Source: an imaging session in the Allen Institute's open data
# VIP cells in a running mouse pulse together to slow stripes and are suppressed by strong, fast ones

Interneurons that make vasoactive intestinal peptide (VIP) are best known for telling the visual cortex that the animal is moving. The mouse in this session ran for 83% of an hour, at a median of 34 cm/s, so that message hardly changed. This left a clear view of what else the cells carry, and it was visual and finely timed. VIP cells spread across 400 µm of cortex rose and fell together in a small ripple as each slow stripe passed. Fast, high-contrast stripes pushed them down almost to the level seen in a resting animal. And when a strong, slow grating ended, most of the few deep cells began to recover while cells near the surface were still falling.

## The circuit and the experiment

From other work, VIP cells mainly inhibit somatostatin interneurons, which inhibit pyramidal cells and also inhibit the VIP cells in return. Active VIP cells are therefore thought to release the pyramidal cells from inhibition. Running excites them. Millman and colleagues (2020, eLife) found that faint gratings moving from front to back excite them too, whereas strong gratings suppress them and drive the somatostatin cells instead.

Here a six-month-old male mouse, head-fixed on a disc, watched drifting gratings with no task. The stripes repeated every 25° of visual angle. Each grating lasted 2 s and moved in one of eight directions, assumed to follow Millman's convention, and was followed by 1 s of grey. Two blocks varied contrast from 5% to 80% at a drift rate of one cycle per second (1 Hz). Two others held contrast at 80% and varied drift from 1 to 15 Hz. Occasional trials were blank, and six minutes of grey divided the session.

The calcium indicator GCaMP6f reported activity in a column of primary visual cortex 400 µm wide, about 9.5 times a second. The account rests on 97 clearly active VIP cells, out of 277 candidate cell bodies, at seven depths from 70 to 336 µm. Activity is the percentage change in fluorescence from baseline (ΔF/F), averaged over cells and over running trials unless stated otherwise. Zero marks that baseline and need not mean silence. No other cell type was recorded, so every mechanism below is an inference.

## 1. The population pulses with each passing stripe

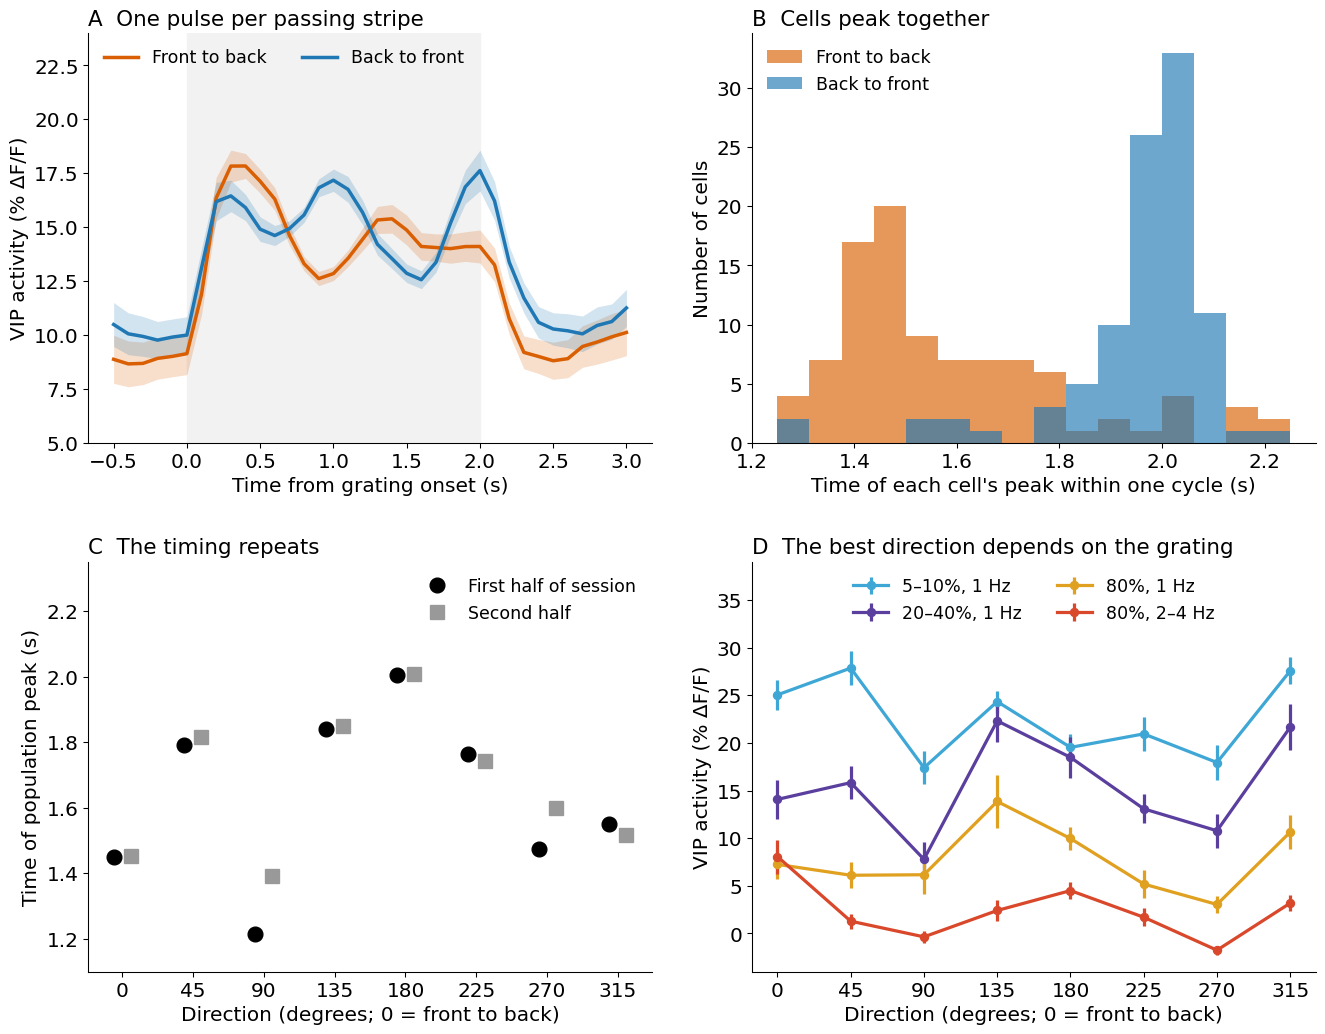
Under a 1 Hz grating of at least 10% contrast, VIP activity rose and fell once per cycle (panel A). In 90 of the 97 cells this rhythm had a timing that depended on the direction of motion, beyond what shuffled trials produced. No cell showed such a 1 Hz rhythm when the grating drifted at other rates.

The surprise is that the cells agreed. If each responded to a different part of the stripe, their rhythms would cancel in the average. Instead, 84% of cells in an average direction peaked within a quarter of a cycle of the rest. Some of that agreement comes from activity they share whatever the direction. But the direction-specific rhythm alone, compared across separate halves of the session, still gave 78%, where chance would give half.

Timing was tightest for back-to-front motion, where 91 cells agreed and the typical cell was only 0.05 s from the common peak (panel B). Reversing horizontal motion moved that peak by about half a cycle. For the six non-vertical directions, its timing repeated between the two halves of the session to within about 0.03 s (panel C). Vertical motion gave less consistent timing.

The pulse was a ripple on a larger response, measuring 1–4% ΔF/F from trough to peak depending on direction. Even so, its timing distinguished front-to-back from back-to-front motion on 78% of single held-out trials, while the mean level of activity gave 50%. One diagonal pair of directions reached 82%. The other two pairs reached only about 50–60%.

Stray light from the screen could mimic such a rhythm, and the background did carry a small ripple that grew with contrast. But the pulse in the cell bodies was largest at 20% contrast, where it was six times that of the surrounding tissue, and it survived in 87 cells with the surrounding signal fully subtracted. Eye movements, and responses to stripes crossing the edge of the screen, remain untested alternatives.

Single VIP cells in anaesthetised mice have been described as only weakly modulated by the passage of stripes (Mesik and colleagues, 2015, Frontiers in Neural Circuits). This session adds that the weak modulation is shared. Cells in one column view nearly the same part of the screen, so a common bias for light or dark could be enough to align them. Mouse visual cortex contains patches dominated by responses to light or to dark (Tring and colleagues, 2022, Nature Communications), and VIP cells that pool the same neighbours could all inherit one such bias. That is a guess. If it holds, the release from inhibition is slightly stronger at a particular moment in each stripe's passage.

## 2. The favoured direction changes with the grating

At 5–10% contrast the cells showed the published bias (panel D above). The three directions with a front-to-back component gave 27% ΔF/F and their opposites gave 22%, and 78 cells leaned that way. Every direction nonetheless lifted activity above the blank level of 11%.

At 20–40% contrast that bias had gone, with 17% against 18%. The cells now favoured one diagonal axis, travelled either way, which gave 22% against 15% for the other diagonal. At 80% contrast, 90 cells favoured that same diagonal.

One preference persisted. Among the slow gratings, horizontal motion gave 4–7 percentage points more than vertical motion at low, middle and high contrast. When strong gratings moved at 2–4 Hz, the diagonal preference faded and this one dominated. Horizontal motion left activity at 6% and vertical motion drove it to −1%, a difference with the same sign in 92 cells. Each of these preferences appeared in both halves of the session, and running speed did not differ with direction in the contrast blocks.

The population thus has no single preferred direction. A steady advantage of horizontal over vertical motion is overlaid by biases that come and go, and most cells share them. A plausible reading is that excitation and inhibition are tuned differently, and that contrast and drift rate decide which one shapes the response. The diagonal may be a peculiarity of this patch of cortex, or of how this mouse's eye faced the screen.

## 3. Fast motion deepens the suppression by strong gratings

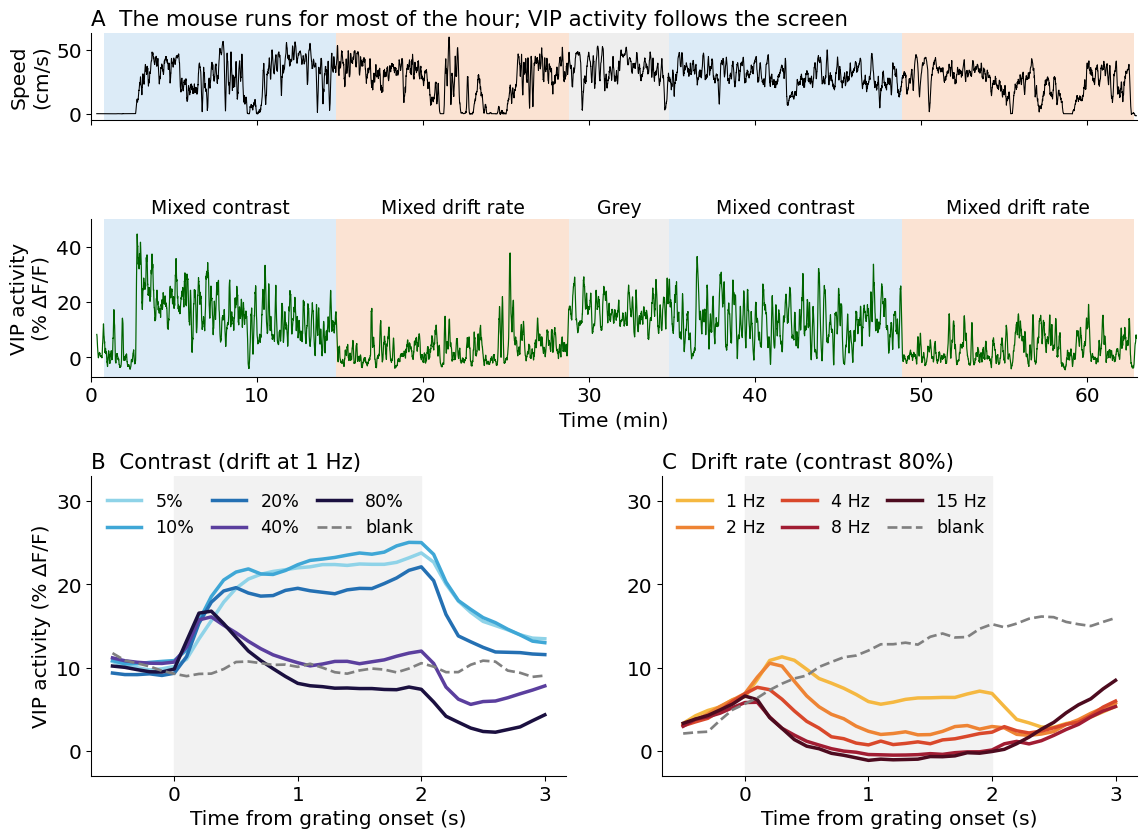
The standard result held (panel B). Gratings of 5% and 10% contrast raised activity to 22–23% ΔF/F, and each excited 66 cells relative to blanks. Their margin was smaller over the 17% that the cells sustained through six minutes of grey. In all, 87 cells did best at a contrast of 20% or less.

Strong, slow gratings suppressed the population only partly. At 80% contrast and 1 Hz, 65 cells first gave a brief burst that peaked at about 0.3 s. The population then settled near 9%, with 44 cells below their blank level and 19 above it. Measured against prolonged grey, 62 cells were suppressed.

Faster drift progressively removed both the burst and the plateau (panel C). Activity averaged 7% at 1 Hz, 3% at 2 Hz, and about zero at 8 and 15 Hz. At 15 Hz, 80 cells were suppressed and three were excited, and the decline was under way by 0.2 s. The running mouse's VIP cells were then almost as quiet as when it stood still before the same gratings (−2%). Fast gratings also slowed the mouse, by about 7 cm/s at 15 Hz, but the suppression was just as deep on trials when it never dropped below 20 cm/s.

The probable mechanism is a race between early excitation and slightly later inhibition, perhaps from somatostatin cells. Fast motion could either weaken the excitation or strengthen the inhibition, and calcium signals cannot tell which.

When a blank interrupted the run of strong gratings, activity climbed smoothly from 2% to 16% over about three seconds. VIP cells are known to ramp up when an expected image is omitted (Garrett and colleagues, 2020, eLife). Here the ramp levelled off close to the level on prolonged grey, when no grating was due. Blanks among the mixed contrasts, where activity was already near 10%, brought no ramp. Recovery from suppression is therefore the simpler explanation, in line with the account of ramps given by Huang and colleagues (2026, Science Advances).

## 4. Activity sank for minutes after the first run, and stayed low under strong gratings

The mouse sat still for the first two and a half minutes and then set off (panel A above). VIP activity leapt to 40% ΔF/F over the first ten seconds, although the mouse was moving at only 13 cm/s.

For the next four minutes even gratings of 40–80% contrast left the cells at 22%. By the last four minutes of that block they gave 9%. This decline was general: activity under faint gratings fell from 28% to 19%, and on the few blanks from 15% to about 5%. In the second contrast block, faint gratings were back at about 22% while strong ones gave a steady 6%. The gap between faint and strong had grown from 6 percentage points at the start to 15.

The textbook suppression was absent from the population average in the first contrast block, where 80% gratings gave 14% and the few blanks gave 9%. In the second block the order reversed, to 5% against 11%.

Fading of the indicator fits poorly, because activity under faint gratings recovered. Two-thirds of the cells slowly brightened or dimmed by a factor of 1.5 or more, probably as the focus drifted, but the 23 steadiest showed the same course. The mouse ran at about 30 cm/s both in its first four minutes of running and in the second contrast block.

One guess is that a surge of arousal at the first run lifted VIP cells under every stimulus and took minutes to fade. A much briefer surge came at 25 minutes, just after another long rest, when activity reached 59% during a strong, slow grating, the highest of any trial. The widening gap might instead reflect growing familiarity, since Garrett and colleagues found that novel images drive VIP cells and familiar ones suppress them. The slow change happened once, and this session cannot separate the two.

## 5. Deep cells start to recover while shallow cells are still falling

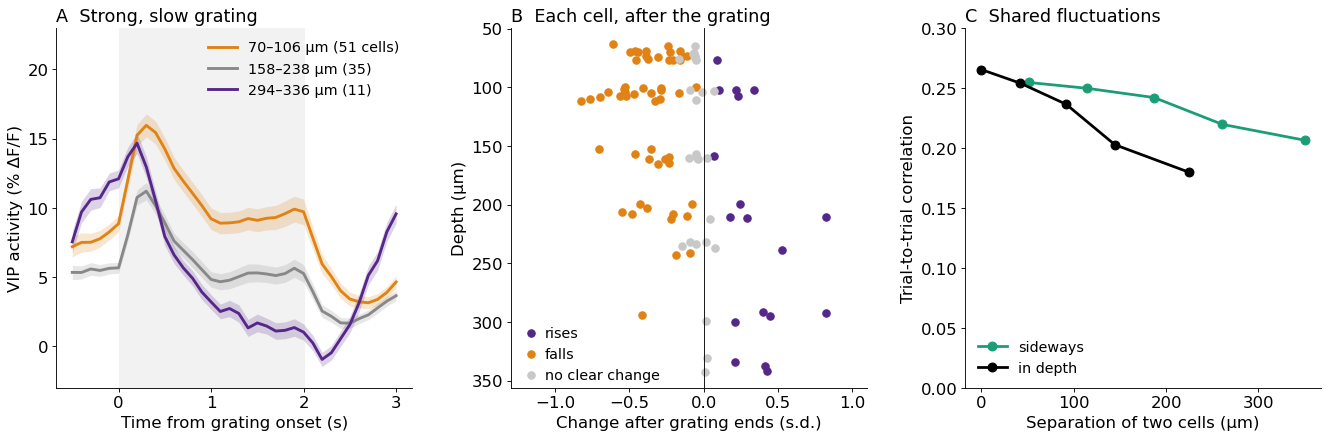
Faint gratings excited cells at every depth, with no reliable gradient. Depth showed most clearly when a strong, slow grating ended (panels A and B).

Cells at 70–106 µm held about 10% ΔF/F late in the grating, then fell to 3%, reaching their low point 0.7 s after it vanished. Cells at 294–336 µm had been pressed down to about 1%. They turned upward after only 0.2 s and averaged nearly 10% within a second, although two cells supplied about two-thirds of that rise and the other nine averaged 4%. Of the 51 shallow cells, 35 fell and five rose after the grating. Of the 11 deep cells, seven rose and one fell. The middle depths lay in between.

The rank correlation between depth and this change was 0.40. It appeared in both halves of the session and remained after allowing for each cell's brightness, signal quality and level during the grating. It weakened to 0.31 without the five deep cells most exposed to signal leaking from another imaging plane. It was also specific to slow gratings, because after 15 Hz most cells rose at every depth.

Most of the rise was a return towards the grey-screen level, and only two cells clearly overshot. One of them, at 294 µm, was barely active on prolonged grey (2%) yet reached 23% a second after a strong, slow grating. It signalled the end of a stimulus.

Two other minorities were sorted by depth. Twelve cells were already suppressed at 20% contrast, which excited most of their neighbours, and 11 of them lay in the two shallowest planes. Twelve cells were consistently most active, or least suppressed, at 8–15 Hz, and ten of them lay at 158 µm or deeper.

Shallow cells may keep receiving excitation during a strong grating, which masks an inhibition that outlasts it. Deep cells would then get less of that excitation and be released sooner. In somatosensory cortex, multipolar VIP cells lie mainly in upper layer 2, bipolar ones extend deeper, and their excitatory synapses are regulated differently (Stachniak and colleagues, 2021, Journal of Neuroscience). Different subtypes may underlie the gradient here, but none was identified, and the deep sample is small.

## 6. Distance matters little within the column

With the effects of the grating and running speed set aside, pairs of cells still fluctuated together from trial to trial, with a mean correlation of 0.23. A single shared fluctuation accounted for 26% of this leftover variation.

The correlation fell only from about 0.26 for neighbours within 75 µm to 0.21 for cells more than 300 µm apart sideways (panel C above). The same gentle slope held for pairs in different planes and on the grey screen. The fall with depth was steeper, to 0.18 for cells more than 180 µm apart, even though the dimmer deep cells were well correlated with one another (0.26).

Similarity of stimulus preference hardly changed with sideways distance: it was 0.51 for near pairs and 0.50 for far ones. Together with the common pulse, this suggests that the cells draw on input that spans the whole column, with a small local addition. Unmeasured changes in arousal could supply much of the shared fluctuation.

## 7. Running matters, speed does not, and restarts add a small kick

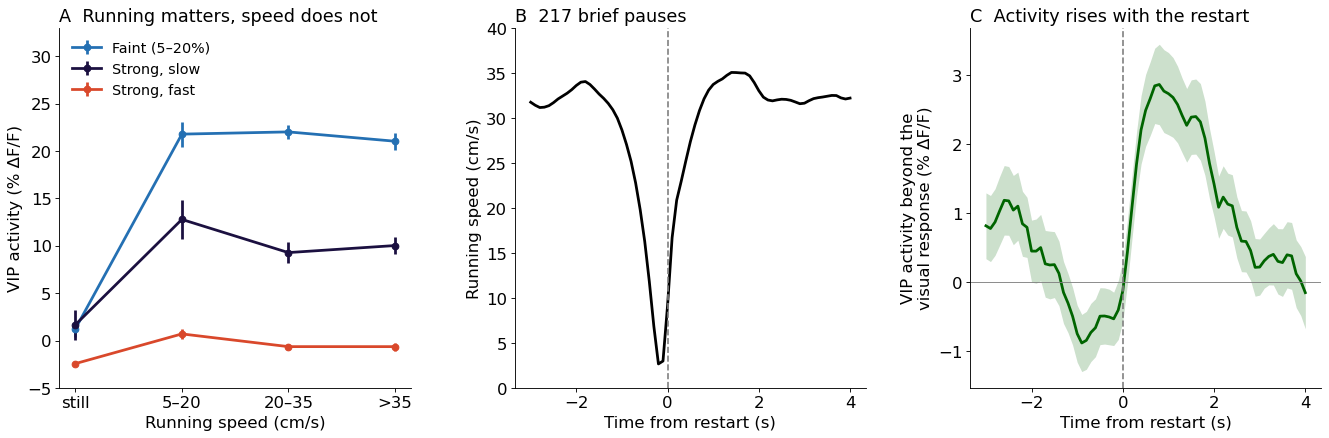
Faint gratings, here 5–20% contrast, gave 1% ΔF/F when the mouse was still and 22% when it ran, and 92 cells were significantly more active during running (panel A). That comparison rests on only 22 still trials, 19 of them from the opening minutes, so it mixes movement with general arousal.

Once the mouse was running, speed added nothing. Faint gratings gave 22%, 22% and 21% at slow, medium and fast paces. Across running trials, the identity of the grating predicted 60% of the variation in the population response on held-out trials, and speed predicted none.

Changes of pace did register. The mouse made 217 brief pauses, typically dropping below 5 cm/s for only 0.2 s before regaining full speed (panel B). With the visual response set aside, activity rose by an average of 3.3% ΔF/F from its level just before the restart and peaked 0.8 s after it (panel C). About two restarts in three brought a rise. Fifty-four cells rose and four fell. The kick was as large on the grey screen, and bright but inactive structures showed nothing comparable, which argues against movement of the brain.

The cells gave no reliable warning of what the mouse would do. Their rise began at about the moment of the restart. Activity seemed to sag before braking, but the sag disappeared for the 55 pauses that followed at least four seconds of steady running. It may be the tail of the previous kick.

The likely source is a movement-related signal, perhaps neuromodulatory, that saturates at a slow pace and is refreshed when the animal sets off again.

## What this suggests about the circuit

In this one mouse, running, or the arousal that came with it, made the VIP cells available, and the visual scene then largely decided how active they were and when. They acted largely as one body across the column, sharing their preferred directions and even their timing within a stripe. If they disinhibit pyramidal cells here as they do elsewhere, that release is greatest for faint patterns, is withdrawn within a fraction of a second by strong, fast motion, and may return first through the deeper cells after a strong, slow pattern ends. Recording somatostatin and pyramidal cells alongside them would show whether those cells feel the pulse.

